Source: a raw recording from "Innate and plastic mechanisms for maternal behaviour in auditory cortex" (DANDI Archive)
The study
Mouse pups away from the nest emit ultrasonic distress calls, and virgin females can learn to retrieve them while co-housed with a mother and litter. The authors imaged calcium in excitatory or inhibitory neurons of female auditory cortex during pure tones, recorded pup calls, and calls morphed to be faster or slower, to ask how much call sensitivity is innate and how experience and oxytocin shape it.

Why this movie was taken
It is one of many recordings across mice, cell types and sound sets, not selected for what it shows. It is in vivo two-photon imaging of inhibitory neurons in the left auditory cortex of a pup-experienced (co-housed) virgin female, C57BL/6. One grey panel; cells brighten as calcium rises with firing. The indicator is not named. Calls with changed inter-syllable intervals were played, but sound times are not stored. The session label includes '61f' and '71b', listed as prototypical calls; its exact meaning is unsure. Clip 0-58.62 s, 230 frames, about 0.26 s apart, from raw frames 323-556 of 820. Running mean of 5 frames (1.3 s) blurs fast onsets; lightly smoothed, fixed contrast, no motion or bleaching correction. Fine flicker is photon noise. Scale unknown; the picture may be rotated or mirrored.

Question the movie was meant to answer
Do inhibitory neurons in an experienced female change their calcium signal while tempo-morphed pup calls are played, and if so, which cells and when?

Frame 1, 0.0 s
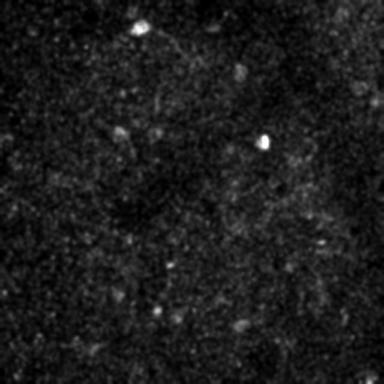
Inhibitory interneurons in the auditory cortex of an experienced virgin female are at mostly low calcium as the clip opens. They release GABA onto excitatory cells and onto each other, setting the gain and timing of responses to sound. When one fires, voltage-gated channels let calcium into the soma and dendrites, the indicator brightens, and the signal decays over about a second or more as calcium is pumped out, so brightness follows recent spiking rather than single spikes.

In cortex generally, interneurons are about a fifth or fewer of the neurons, which fits the sparse scatter of labelled somata here. The haze between them probably comes from their fine dendrites and axons, and a few processes can be followed, including one running beside the brightest soma near the edge and one trailing from a dimmer cell. Two somata stand out strongly, while most others barely rise above the haze. Those two may be firing, or may simply hold more indicator or be unhealthy and calcium-loaded; a single frame cannot separate these, but rise and decay would.

The experiment asks whether calls with altered syllable timing recruit these cells, singly or together. Without stored sound times, synchronous rises would suggest a shared drive, not prove a sound response.

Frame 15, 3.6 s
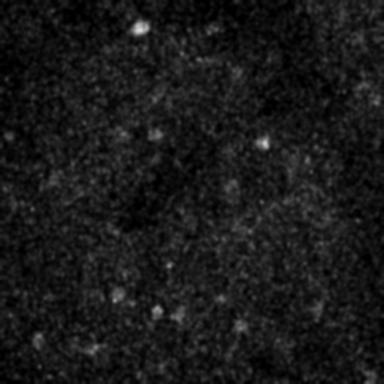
Several interneurons rise briefly together and then fall together, so a subset is already sharing a calcium event. The edge soma, the left cell of the pair and the upper soma all gain over the first second or so, hold until about 2 s, and lose a third to two thirds of that signal by 3.6 s. The mid-field soma dims over the same period, with a pause near 2 s. The left cell's partner and a few lower somata go the other way and become slightly clearer.

A shared excitatory input followed by calcium clearance over a second or two would produce this. Neurites near the edge soma and several small puncta shine while those somata are bright and dim with them, as calcium entering dendrites and boutons during spiking would do. The few that gain late are mostly somata.

Fading down to less than two thirds of its peak argues against the edge soma being locked at high calcium. A small, uncorrected change in focal depth could add to some of the losses. Nothing ties this rise to a call.

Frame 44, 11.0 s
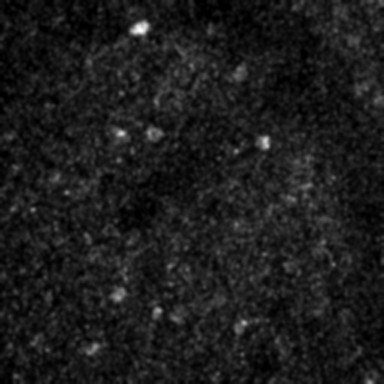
Two sets of interneurons are active in turn. The edge soma sinks to about a third of its earlier peak by 6 to 7 s, the mid-field cell and the left cell of the pair sink with it, and the upper soma fades into the haze. During that lull the left cell's partner brightens from about 7 s, roughly doubling by 7.9 s, and then loses the gain in about a second. The larger lower soma and two other lower somata gain over the same time, so a shared drive reaching this second set is plausible. The partner's dark centre is probably its nucleus excluding indicator, as in healthy cells generally.

The first set then recovers. The edge soma more than doubles by 11 s, the mid-field cell peaks near 10.3 s, and the left cell and upper soma return unevenly. Neurites beside the edge soma and scattered puncta light up with them, while almost nothing else disappears. Renewed firing that carries calcium into dendrites explains this best, although a small depth change cannot be excluded. The two sets could inhibit one another, since interneurons contact each other, but alternation alone does not show that. A call response remains unproven.

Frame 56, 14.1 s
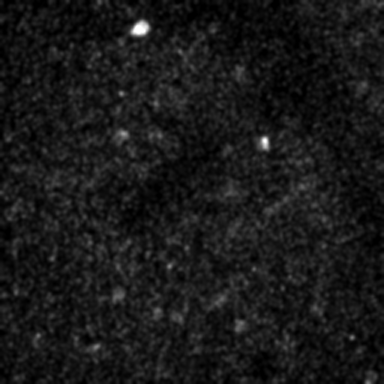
Several interneurons crest together at about 12 s and then fade, a short shared calcium rise. The left cell of the pair, the upper soma and two lower somata all peak between 11.5 and 12.5 s and lose about a third to three fifths of their signal by 13.6 to 14.1 s. The edge soma climbs with them but gives up only a little. The haze of fine neurites is at its strongest near the same time, and a few bright puncta below the left cell appear and go, as would be expected if dendrites and boutons were loaded with calcium by the same firing. The fading over one to two seconds is about the speed of calcium clearance.

The mid-field soma departs from this pattern, dipping near 12.8 to 13.3 s and brightening again by 14.1 s, when the edge soma also turns upward. It may receive a different mix of input. The right cell of the pair nearly loses its ring, so a slight depth change may contribute there.

A common excitatory drive to part of the population fits the shared crest. Without sound times it could be a response to a call, to the animal's own movement, or spontaneous.

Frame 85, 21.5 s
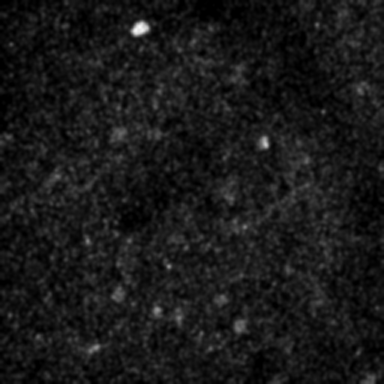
Four interneurons rise and fall together three times, which looks like repeated shared firing. The edge and mid-field somata and the left cell of the pair are bright near 15 s, 18.4 s and 20.5 s and weak near 16.7 s, 19.3 s and again by 21.5 s. The dip at 19.3 s is shallow, and the mid-field cell loses more of its signal by the end than the edge cell does. The upper soma joins weakly in the first rise and strongly in the next two.

Fine neurites in the upper tissue and scattered puncta appear at the bright times and fade at the dim ones. Spikes in many interneurons carry calcium into dendrites and axons, so a cell's neurites should brighten with its soma. Tissue sliding through focus could do this too, but it should bring other structures in as these leave, and few do. Lower somata hold steady through the dips.

The cells therefore probably share an excitatory or modulatory input, or are coupled to one another. The rises are about two to three and a half seconds apart. That might reflect repeated sounds or the animal's own state, and this recording cannot tell which.

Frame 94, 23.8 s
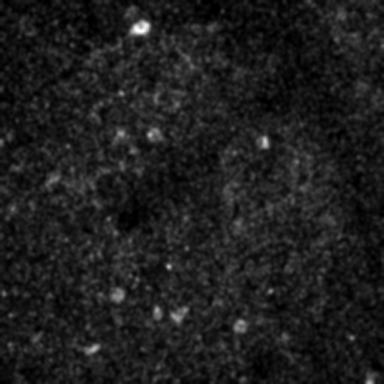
Many interneurons gain calcium together, the broadest shared rise so far. Little happens until about 22.5 s. The right cell of the pair then regains its ring and more than doubles by 23.8 s, while its left partner, the larger V-shaped lower soma and several neighbours rise with it. The edge soma dims until 22.8 s and turns upward sharply in the last second. The haze between the somata, made of fine dendrites and axons, brightens too, so the rise reaches well beyond the resolved cell bodies. The 1.3 s averaging would turn even a sudden step into a ramp of about this length.

A common excitatory drive is the simplest explanation, because cells that have not been rising together now do so, and small structures emerge across the tissue while very few vanish. The mid-field soma hardly changes, so the drive does not reach every cell.

The edge soma opens a dark centre, probably its nucleus excluding indicator, which makes calcium overload unlikely. The change in its outline suggests a slight shift of focus as well, too small to explain the whole event. Without sound times, the rise cannot be assigned to a call.

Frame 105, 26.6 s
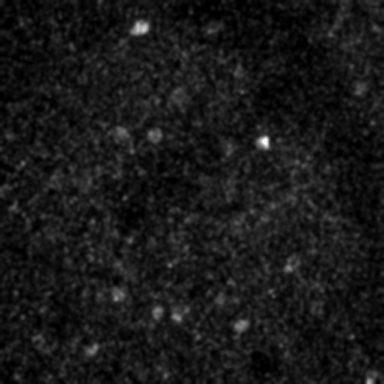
The shared rise lasts about three seconds and then collapses. The haze of fine neurites stays high from 24 to 25.5 s, about half again above its level before the event. Different interneurons crest at different moments within it. The left cell of the pair peaks near 24.3 s, while the larger V-shaped lower soma, the small soma beside it and the right cell of the pair peak at about 25.5 to 26.1 s. By 26.6 s the V-shaped soma has lost more than half its signal, the right cell about a third, and the haze has dropped back. The dark, probably vascular gap looks less distinct only because the tissue around it has dimmed.

This is how a burst of common excitation to part of the population would look, followed by clearance and perhaps by inhibition. Such a drop across many cells within a second is also about what the averaging makes of an abrupt stop.

Two cells go their own way. The edge soma dims until about 26 s and only begins to recover. The mid-field soma, flat throughout, rises by about four fifths between 25.9 and 26.6 s as the others fall, a good candidate for separately timed firing. No call response can be assigned.

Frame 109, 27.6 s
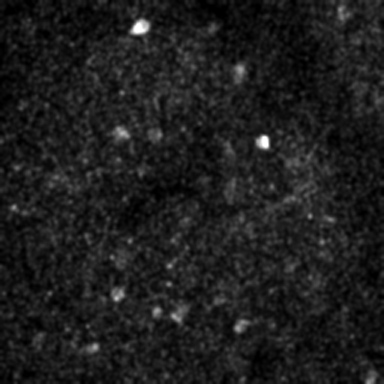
Four interneurons rise together over about a second, the same set that has brightened together before. The upper soma, above the mid-field cell, emerges from the haze and almost triples, the left cell of the pair nearly doubles, and the edge soma gains by more than half. The mid-field soma began its climb about half a second earlier and adds to it. The haze of fine neurites and several small puncta strengthen in step, as shared firing that fills dendrites and boutons with calcium would produce.

The left cell's partner dims a little further, and the two lower cells that crested in the previous event stay low, while one other lower soma rises modestly. Two or three faint somata that were visible a second ago fade. The activity has therefore passed from one set of interneurons to another. Interneurons inhibit one another, so the active set could be suppressing the other, but the two could equally be driven by separate inputs.

More structures appear than vanish, and the probable vessel keeps its place and shape, so a change of depth is at most a minor contributor. Because the mid-field cell leads by less than the averaging window, its head start is uncertain.

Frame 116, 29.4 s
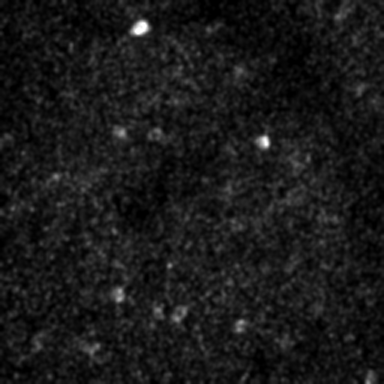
The shared rise of the four interneurons crests and subsides. The upper soma and the left cell of the pair peak at about 27.9 s and lose about half and two fifths of their signal by 29.4 s. The mid-field cell declines more slowly from 27.6 s. The edge soma peaks last, near 28.4 s, and slips by only about a tenth. The haze of neurites and several small puncta fade over the same second and a half. Calcium clearance after a common burst explains a decline that is shared but graded from cell to cell, because cells differ in how much they fired and how fast they pump calcium out.

The left cell's partner shows a small gain around 28.4 s and then a thin ring, and the V-shaped lower soma also becomes ring-like as it dims. Rings are expected where a soma is dim enough for the nucleus, which probably excludes indicator, to stand out, and a slight change of depth could help to reveal them. One lower soma stays bright throughout, so the loss does not affect every cell.

The rise and fall together last about three seconds. They support shared excitation of a subset but cannot be linked to a call.

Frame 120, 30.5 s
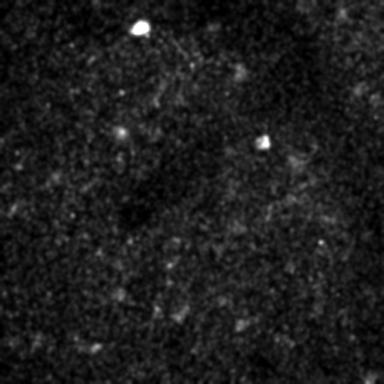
The same four interneurons fire up again, little more than two seconds after their last crest. The left cell of the pair gains about two thirds and becomes compact, the upper soma recovers about as strongly, and the edge and mid-field somata climb by about a fifth to a quarter. Their rise begins at about 29.7 s and is still under way at 30.5 s.

Fine neurites light up with them: one below the edge soma, one above the pair, one beside the left cell, and a scatter of bright puncta that are probably boutons or neurites crossing the plane. Spiking carries calcium into dendrites and axons as well as somata, so this is what shared firing should look like. Far more structures appear than disappear, which a simple change of depth would not readily produce.

The left cell's partner and most lower somata weaken, the partner losing its ring by 29.9 s. They may be clearing calcium from the previous event or may be inhibited by the active set, and the frames cannot separate these. A second rise so soon suggests that the set receives repeated common input, but sound, movement and internal state all remain possible sources.

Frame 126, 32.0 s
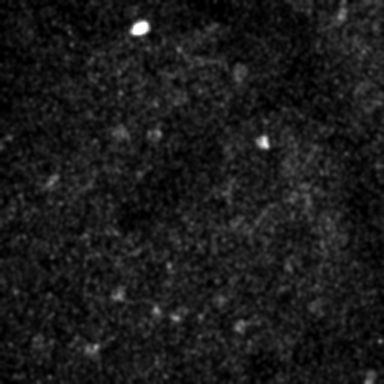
The four-cell event crests at about 31 s and fades. The left cell of the pair loses half its signal by 32 s and flattens into a faint patch, the upper soma drops by more than two fifths to a faint disc, and the mid-field cell falls by about a quarter. The edge soma peaks at 31 s and has lost only about a tenth. The bright puncta and most neurites dim with them, so cell bodies, dendrites and probable boutons are all giving up calcium together, as they would after a shared burst. One neurite running toward the upper soma stays visible and becomes clearer as the other branch fades, so a slight change of depth may accompany the decline.

The left cell's partner recovers a dim ring by 31.2 to 31.7 s. Release from inhibition could do this, since interneurons inhibit one another, but the gain is small and the ring may only show better against a dimmer background. The lower somata barely change.

The edge cell therefore holds calcium longest. It may fire for longer, clear more slowly, or saturate its indicator, and brightness alone cannot choose among these. No call response can be assigned.

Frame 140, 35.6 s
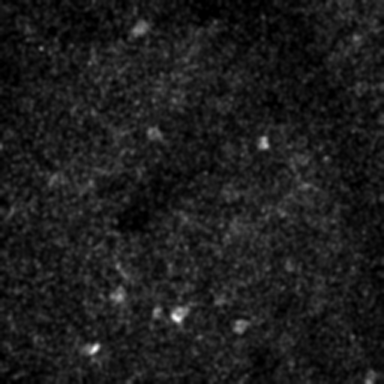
The four-cell set runs down to its lowest level while lower interneurons begin to fire. The edge soma decays smoothly from 32.5 s, halving about every two seconds, to a dim disc by 35.3 s. The upper soma and the left cell of the pair sink into the haze with their neurites, and the mid-field cell dims more gently. A smooth decline of this kind, with almost nothing emerging in exchange, fits calcium clearance after firing has stopped.

Two lower somata then give the clearest onsets so far. The larger one nearly vanishes at 33.3 s, returns by 34.3 s, and brightens steeply to about five times its minimum by 35.6 s without changing outline. The other, farther down, gains from 34.8 s and almost doubles. A neurite above a third soma lights as that soma rises. The haze of fine neurites starts to climb at 35.3 s, and the probable vessel's gap stands out more because the tissue around it is brighter.

Shared excitation could recruit these cells, and the fall of the first set would remove any inhibition it had been supplying. The 1.3 s averaging hides the true onset speed. No call response can be assigned.

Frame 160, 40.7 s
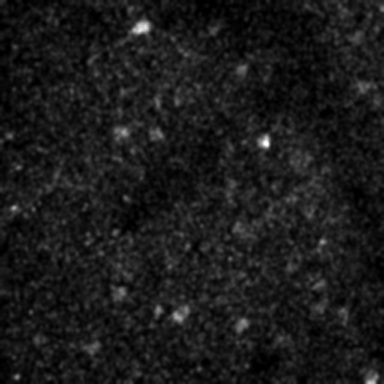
Several interneurons fire together in the strongest shared event so far. Between 35.6 and 36.6 s the right cell of the pair and the larger lower soma's neighbour jump to about three times their level and the larger lower soma itself crests, with short processes showing at its corners. That climb takes about as long as the averaging window, so the underlying step could be abrupt. The haze of fine neurites brightens too, while the edge and mid-field cells stay low, so this is a selective recruitment with little sign of refocusing.

The larger soma and its neighbour then dip at 37.4 s and rebound together at 38.1 s, a second burst riding on the first. The right cell falls to a lower plateau over the same time. The soma farther down is recruited differently: it fades to 37.6 s and peaks again near 38.4 to 38.9 s. A cell at the far corner of the field climbs to its own peak at 38.9 s. All decay by about 40.2 s except the corner cell and, partly, the larger soma.

After 40 s the edge, mid-field, left and upper cells rise with their neurites, so activity passes back to the other set. Common excitation fits both events, but the call link remains untested.

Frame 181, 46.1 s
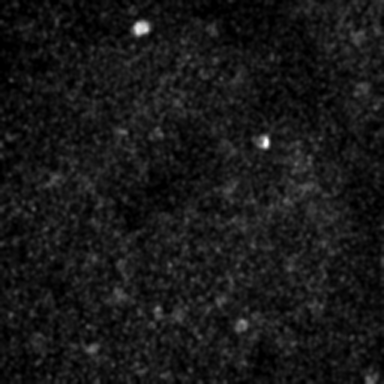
The edge, mid-field, left paired and upper interneurons fire together for several seconds. They gain most of their signal within a second, by about 41.5 s, and then creep upward to a plateau at 43.5 to 44.3 s. The upper soma peaks slightly earlier. Fine processes on both sides of the edge soma and many scattered puncta light up at the start and stay lit. A quick step followed by a plateau fits firing that begins together and is sustained, loading somata, dendrites and boutons with calcium.

The larger lower soma falls to baseline by 41.5 s and the corner cell fades by 44.5 s, both clearing calcium from the event before. The left cell's partner also fades.

The active set then drops together, mostly after 45.1 s. By 46.1 s the left cell and upper soma are almost gone, and the edge and mid-field cells have lost about two fifths. Their neurites and puncta vanish with them and hardly anything appears instead, so firing has probably stopped.

The tissue slides sideways by less than a tenth of a soma's width as the rise begins, so the animal may have moved. In auditory cortex VIP interneurons are activated during movement (PMC6751373), a possible but untested source of this shared drive. A small accompanying depth change cannot be excluded.

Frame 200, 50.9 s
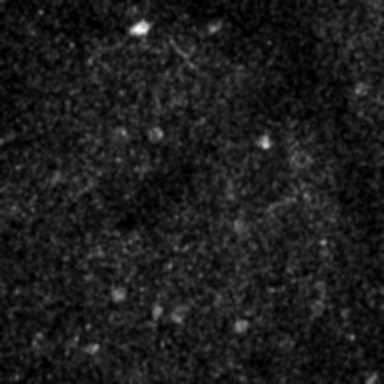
The edge, mid-field and left paired interneurons share a brief second rise, peaking at 47.6 to 47.9 s, before the set goes quiet. The edge soma regains about a third and the left cell doubles from almost nothing, but the upper soma does not join. The edge and left cells then decline, and the edge soma reaches its lowest point at about 50.2 s.

The mid-field cell breaks away. It stays bright and compact until about 49 s and then loses more than half its signal within a second. Longer firing followed by clearance would explain this, and it may have an input the others lack. A curved neurite beyond it is clear at 46.8 s and breaks up later, so its dendrites or a neighbour's may be involved, or the depth may vary slightly.

Activity returns in the last half second. The edge soma climbs steeply with a neurite beside it, and a soma next to the edge cell, previously faint, nearly triples. The left cell is only starting to recover and the upper soma has barely changed. The right cell of the pair regains its ring gradually from about 49 s and several lower somata sharpen. A common drive may be reaching several cells, but no call response can be assigned.

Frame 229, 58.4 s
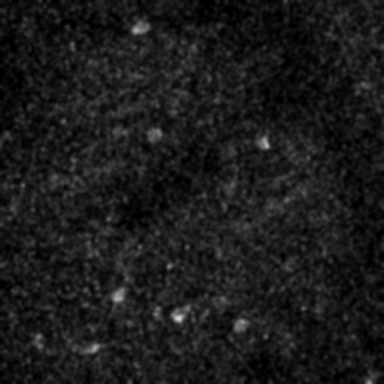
The edge, left paired and upper interneurons share another event, followed by a weaker rise in the other set. All three peak at 52.5 to 52.7 s beside a sharp, branching neurite and many bright puncta, and all fade over the next three seconds as the neurite and puncta go. The soma next to the edge cell crests earlier, near 51.2 s. Almost nothing emerges as these structures dim, so calcium clearance after shared firing is the likeliest reading.

The mid-field cell joins this event only weakly, peaking at 52.2 s. It then rises by about two thirds, on its own, between 54.5 and 55.8 s, when the edge soma is near its floor. That is good evidence for separately timed firing in this cell.

From about 56.5 s the right cell of the pair regains its ring and fills in, and the larger lower soma more than doubles by 58.4 s, showing a short process. Two or three other lower somata gain as well. Both main cells stay below half their level in the event at 36.6 s, and the neighbour that fired with them then rises only slightly, so this may be a partial recruitment of the same group. Firing is the likeliest cause, but this clip alone cannot show which cells respond to calls.

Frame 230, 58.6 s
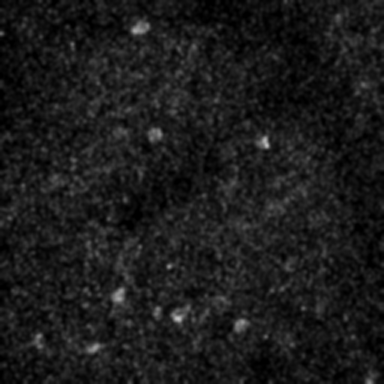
The interneurons hold their calcium state across this last quarter second, with no new event. The right cell of the pair may be very slightly brighter with a firmer rim, but the difference is close to the flicker, and its left partner stays a faint patch. The edge and mid-field cells and the larger lower soma keep their brightness and shape. Because neighbouring frames share most of their averaged data, this steadiness cannot rule out brief firing.

The clip therefore ends with the right cell and lower somata mildly raised and the edge, left and upper cells near their floor, their neurites dark. The two sets of interneurons have tended to be active at different times. The first set brightened with its neurites and puncta while little else disappeared and the probable vessel's gap kept its shape, so shared firing explains most of its changes better than shifting depth. Some depth wobble probably remains. Testing call responses would need motion-corrected traces aligned to sound times and repeated across trials.

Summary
Inhibitory interneurons release GABA onto excitatory neurons and each other, shaping the gain and timing of auditory responses. Spiking admits calcium, and the indicator stays bright until calcium is cleared, so each soma reports recent firing, blurred here by averaging.

The interneurons fall into two loosely alternating sets. The edge, left paired and upper cells, with the mid-field cell more loosely, rose and fell together through the clip, with crests near 1.5, 12, 15, 18.4, 20.5, 28, 31, 44 and 52.5 s. The edge soma's signal ranged about fivefold. The right paired cell, the larger lower soma and its neighbours were active mostly at other times: modestly near 8 s, broadly at 23-26 s, most strongly at 35.6-40 s, and partly again by 58 s.

Neurites and scattered puncta brightened with the first set while few structures disappeared, and the probable vessel's gap kept its shape. A changed focal plane should lose structures as well as gain them, as comparing this field between recordings shows. Shared firing therefore explains most of these changes. Changing rings and neurites still suggest some depth wobble; axial shifts of several microns are known in awake imaging (PMC7318612).

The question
The movie answers this partly. Inhibitory neurons do change their calcium signal during the session, repeatedly and in groups, but whether calls caused this cannot be told. The strongest event is at 35.6-36.6 s, when the right paired cell and the larger lower soma's neighbour tripled as the larger soma crested, followed by a second burst in the lower pair at 38.1 s. The longest is the first set's rise at 40-46 s. The mid-field cell fired separately at 26.1-26.6 s and near 55.8 s. Without sound times, baseline periods or repeated trials, neither tempo sensitivity nor an effect of experience can be judged.

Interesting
1. The edge, left paired and upper cells behave as a co-active ensemble. Their signals correlate at 0.83-0.87 here, and at 0.57-0.85 in two other recordings of the same field, one with tones, so morphed calls are not required. A shared state signal is one guess: VIP interneurons in auditory cortex are activated during movement (PMC6751373). Electrical coupling, which promotes synchronous firing between layer 1 interneurons (PMC4987578), is another. Confidence is moderate for the ensemble and low for its cause. Imaging with a calcium-insensitive reference dye, movement tracking and subtype staining would test this.

2. The right paired cell, larger lower soma and its neighbour fired together at 36 s but do not co-vary consistently in those other recordings, where the larger soma is barely visible. Their event is probably a specific input and not a fixed coupling or shared depth. Confidence is low to moderate. Sound-aligned repeats would show whether one particular call recruits them.

3. The mid-field cell often joins the edge cell's set but also fires apart from it, outlasting it near 49 s and rising alone near 55.8 s. It could receive an extra input or belong to another interneuron class. Confidence is moderate that its timing differs and low on why. Motion-corrected traces across repeated calls, with subtype staining afterwards, would test this.

